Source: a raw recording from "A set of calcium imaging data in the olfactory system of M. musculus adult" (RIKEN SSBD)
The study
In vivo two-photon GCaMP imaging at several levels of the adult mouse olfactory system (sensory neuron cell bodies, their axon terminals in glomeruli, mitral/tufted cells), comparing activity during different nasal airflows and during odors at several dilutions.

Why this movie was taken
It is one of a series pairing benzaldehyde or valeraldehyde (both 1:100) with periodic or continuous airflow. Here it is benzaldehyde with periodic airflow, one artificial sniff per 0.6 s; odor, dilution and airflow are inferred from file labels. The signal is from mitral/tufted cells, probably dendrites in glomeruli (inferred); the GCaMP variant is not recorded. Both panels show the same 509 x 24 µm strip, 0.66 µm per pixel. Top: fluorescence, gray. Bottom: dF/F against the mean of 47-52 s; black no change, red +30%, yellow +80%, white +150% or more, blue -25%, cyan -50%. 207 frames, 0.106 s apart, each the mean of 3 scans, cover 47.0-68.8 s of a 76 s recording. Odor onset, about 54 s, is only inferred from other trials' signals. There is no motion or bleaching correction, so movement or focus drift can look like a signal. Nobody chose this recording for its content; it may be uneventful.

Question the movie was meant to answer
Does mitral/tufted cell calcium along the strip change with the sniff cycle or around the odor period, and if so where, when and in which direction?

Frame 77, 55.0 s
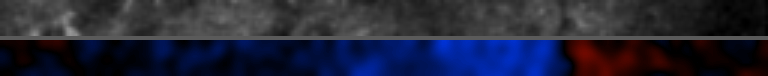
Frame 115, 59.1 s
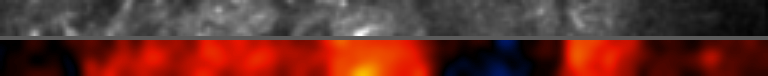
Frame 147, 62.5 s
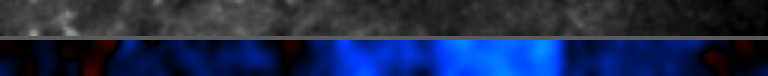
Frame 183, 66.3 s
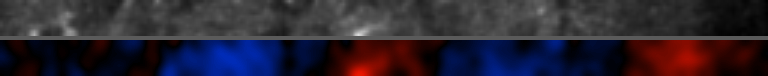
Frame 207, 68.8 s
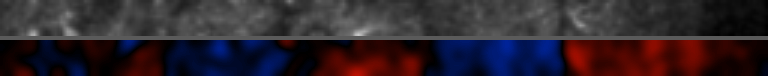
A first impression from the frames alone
Post-odor suppression follows how well tufts followed airflow, not how strongly they responded to odor. At 61.9-62.6 s the compartments rank in suppression much as they do in pre-odor sniff troughs. Tufts before the gap are deepest (about -30 to -40%), tufts around the middle process next (-20 to -25%), and tufts beyond the gap weakest of the three (-10 to -17%). The odor response ranks differently: tufts beyond the gap and around the middle process reached about +115-120%, while those before the gap reached only about +60-65%. Fatigue or calcium-activated currents scaled to each tuft's own odor response would predict the deepest suppression where odor drove most. The pattern instead suggests (inference) that sensory axons temporarily stop supplying a standing, airflow-dependent drive. One sniff peak is missing and the next is tiny before the gap, as expected if that drive fails. One alternative is trivial: tufts with higher resting calcium simply have more signal to lose.

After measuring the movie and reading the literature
After odor, airflow-active tufts lose most calcium
In one strip of mouse olfactory bulb, calcium in output-neuron dendrites dips below its earlier level for one to a few seconds after a strong odor, and under pulsed airflow (4 of 4 trials) the dip is deepest where sniffs had driven the most calcium, but under steady airflow (2 of 2 trials) it follows the odor response instead.

What was not tested comes first. No sensory axons or inhibitory cells were examined, so the cause of the dip is inference. All six movies are trials of one strip, with one steady-airflow trial per odor.

Mitral/tufted dendrites in this strip beat with each artificial sniff before odor. Benzaldehyde drives most of the strip for about six seconds. When it ends, calcium drops below its earlier level for a second or more. The first reader noticed that the drop was largest where the sniff beat had been largest, not where odor had driven the tissue hardest.

The pixels confirm this. In movie 51 the tufts before the dark gap fall 34%, those around the middle process 22% and those beyond the gap 13%, while their odor responses were 33%, 75% and 71%. In 4 of 4 pulsed-airflow trials, two with each odor, depth ranks with swing (rho 0.76-0.94) and not with odor response (-0.18 to -0.34). Drift, clipping and averaging do not explain it.

The two steady-airflow trials limit the interpretation. With almost no sniff beat to lose, four of the five compartments still fall 36-59%, and depth follows odor response in 2 of 2. So following airflow is not a general rule.

The tufts before the gap suggest why. Pulsed airflow raises their baseline 1.4- to 1.8-fold over steady airflow, yet after the same odor they end within 4-15% of the same level in 4 of 4 comparisons, or 13-30% with a stricter fixed time window. They lose more because they had more airflow-related activity to lose, a refined form of the reader's own trivial alternative. Across all compartments, 13 of 20 same-odor pairs match within 10%, against 6 of 20 cross-odor pairs. Outside these tufts, however, baselines hardly differ, and the low level is no reliable improvement on them (9-15 of 20 bins), so a floor independent of airflow is not established for the whole strip.

The sniff beat also weakens, depending on place and odor. Beyond the gap 60-95% remains just after benzaldehyde but only 6-11% after valeraldehyde, while neighbouring compartments recover sooner. This argues against an airflow pause. It fits sensory axons that briefly stop supplying drive; inhibition in the bulb fits nearly as well. Own odor response also contributes in some trials.

The nearest paper I opened shows that steady nasal airflow abolishes the rhythm but leaves continuous mitral firing in rats. What remains new is the link between that airflow-driven activity and the size of the dip after odor. The probable source paper was not readable and may show these traces.

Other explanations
1. 'More to lose'. Raw resting brightness does not explain it (rho 0.08-0.32 in periodic trials). But active calcium above the lowest level does almost by definition, and swing is bounded by it, so a refined form is largely right (about 70%; overlaps the best explanation).

2. Fatigue or calcium-activated currents scaled to own odor response. Against: rho -0.18 to -0.34 in 4 of 4 periodic trials; B and C reverse between odors. For: in 2 of 2 continuous trials odor response predicts depth (partial r 0.86-0.89); in 3 of 4 periodic trials it adds something once swing and brightness are held (partial r 0.49, 0.71, 0.56; 0.05 in movie 51); D responds more to valeraldehyde and falls more after it. Contributor about 30%.

3. Inhibition within the bulb after odor. Could give a place- and odor-specific low level. Nothing here excludes it (about 35% as main cause).

4. Airflow pause or valve artefact at odor end. Against: in movie 54 at 1.8-3.0 s B 0.97, C 0.72 and A 0.69 of their rhythm while D is 0.31 and E 0.22; the drop also occurs with continuous airflow. A brief added dip is not excluded. About 7%.

5. Skipped sniffs plus indicator decay only. Against: B-E also fall 36-59% where no sniffs preceded. About 7%.

6. Motion, focus, bleaching, averaging. Against: sub-pixel shifts, flat left-end control at odor end. About 3%.

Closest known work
NEAREST OPENED: PMC3027679, passages: in rats, respiratory rhythm needs airflow, and continuous flow gives continuous mitral firing without rhythm. Same: periodic against continuous airflow as the source of baseline activity. Left as new: the dip after odor, its ranking by airflow-driven activity under periodic flow, and its dependence on odor response under continuous flow.

PMC7378796, passages: sniff-locked activity of sensory axons and mitral/tufted cells without odor, citing mechanosensation and Iwata 2017. No post-odor comparison in the passages read.

PMC8474650, passages: a few mitral/tufted glomeruli with off-activity then suppression (2/500) or suppression during odor (9/500); most returned to baseline. No relation to airflow drive in the passages read.

PMC5719977, passages: mitral adaptation and history dependence; no post-odor dip in the passages read.

PMC3610170, passages: sniff bursts at odor offset change activity; here airflow is artificial.

PMC8127944 and PMC8275716: searched for offset terms, nothing comparable found.

From memory only, not tested: inhibition of mitral cells after excitation and silencing of receptor neurons after strong odor are long known.

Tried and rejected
Rejected as explanations: raw resting brightness; display clipping at black; drift; duplicated frames; airflow pause; a fixed fractional drop in C.

Came out against my reading: the general airflow-independent floor, which I had held more strongly, was cut back after a check (little evidence outside C; weaker for benzaldehyde and with a fixed window). My earlier 27-bin summaries (floor ratio 1.00 +/- 0.06 and 1.03 +/- 0.11; slopes 0.92 and 0.86) averaged two periodic trials per odor, used a minimum, and lean on C. Slopes of depth change on baseline change share the baseline term, and cross-odor pairs also give slopes of 0.86-0.93 outside C, so those slopes are no evidence. Valeraldehyde-minus-benzaldehyde depth had no clean predictor (r 0.17 with odor difference, 0.46 with swing difference). D's rhythm after benzaldehyde is not lost (0.95, 0.60), although D falls. Onset peak did not rescue odor scaling in periodic trials (rho -0.47 to -0.79), but it is clipped.

Could the processing produce it? Frames average 3 scans, are smoothed and gamma-coded; averaging over 0.1 s lowers sniff peaks and slightly blurs the dip but cannot make a one-second drop. Taking a minimum favours low values, hence three measures in a check. The colour blur mixes neighbours over about 4 um, far less than a compartment. The excerpt ends at 68.8 s, so full recovery is not seen.

Limits: neighbouring bins are dependent, so no p values; the left end is brighter in movies 54 and 55 (0.32-0.35 vs 0.21-0.23), unexplained, so x<160 was left out of the main tests. All ten searches used (a check refused).

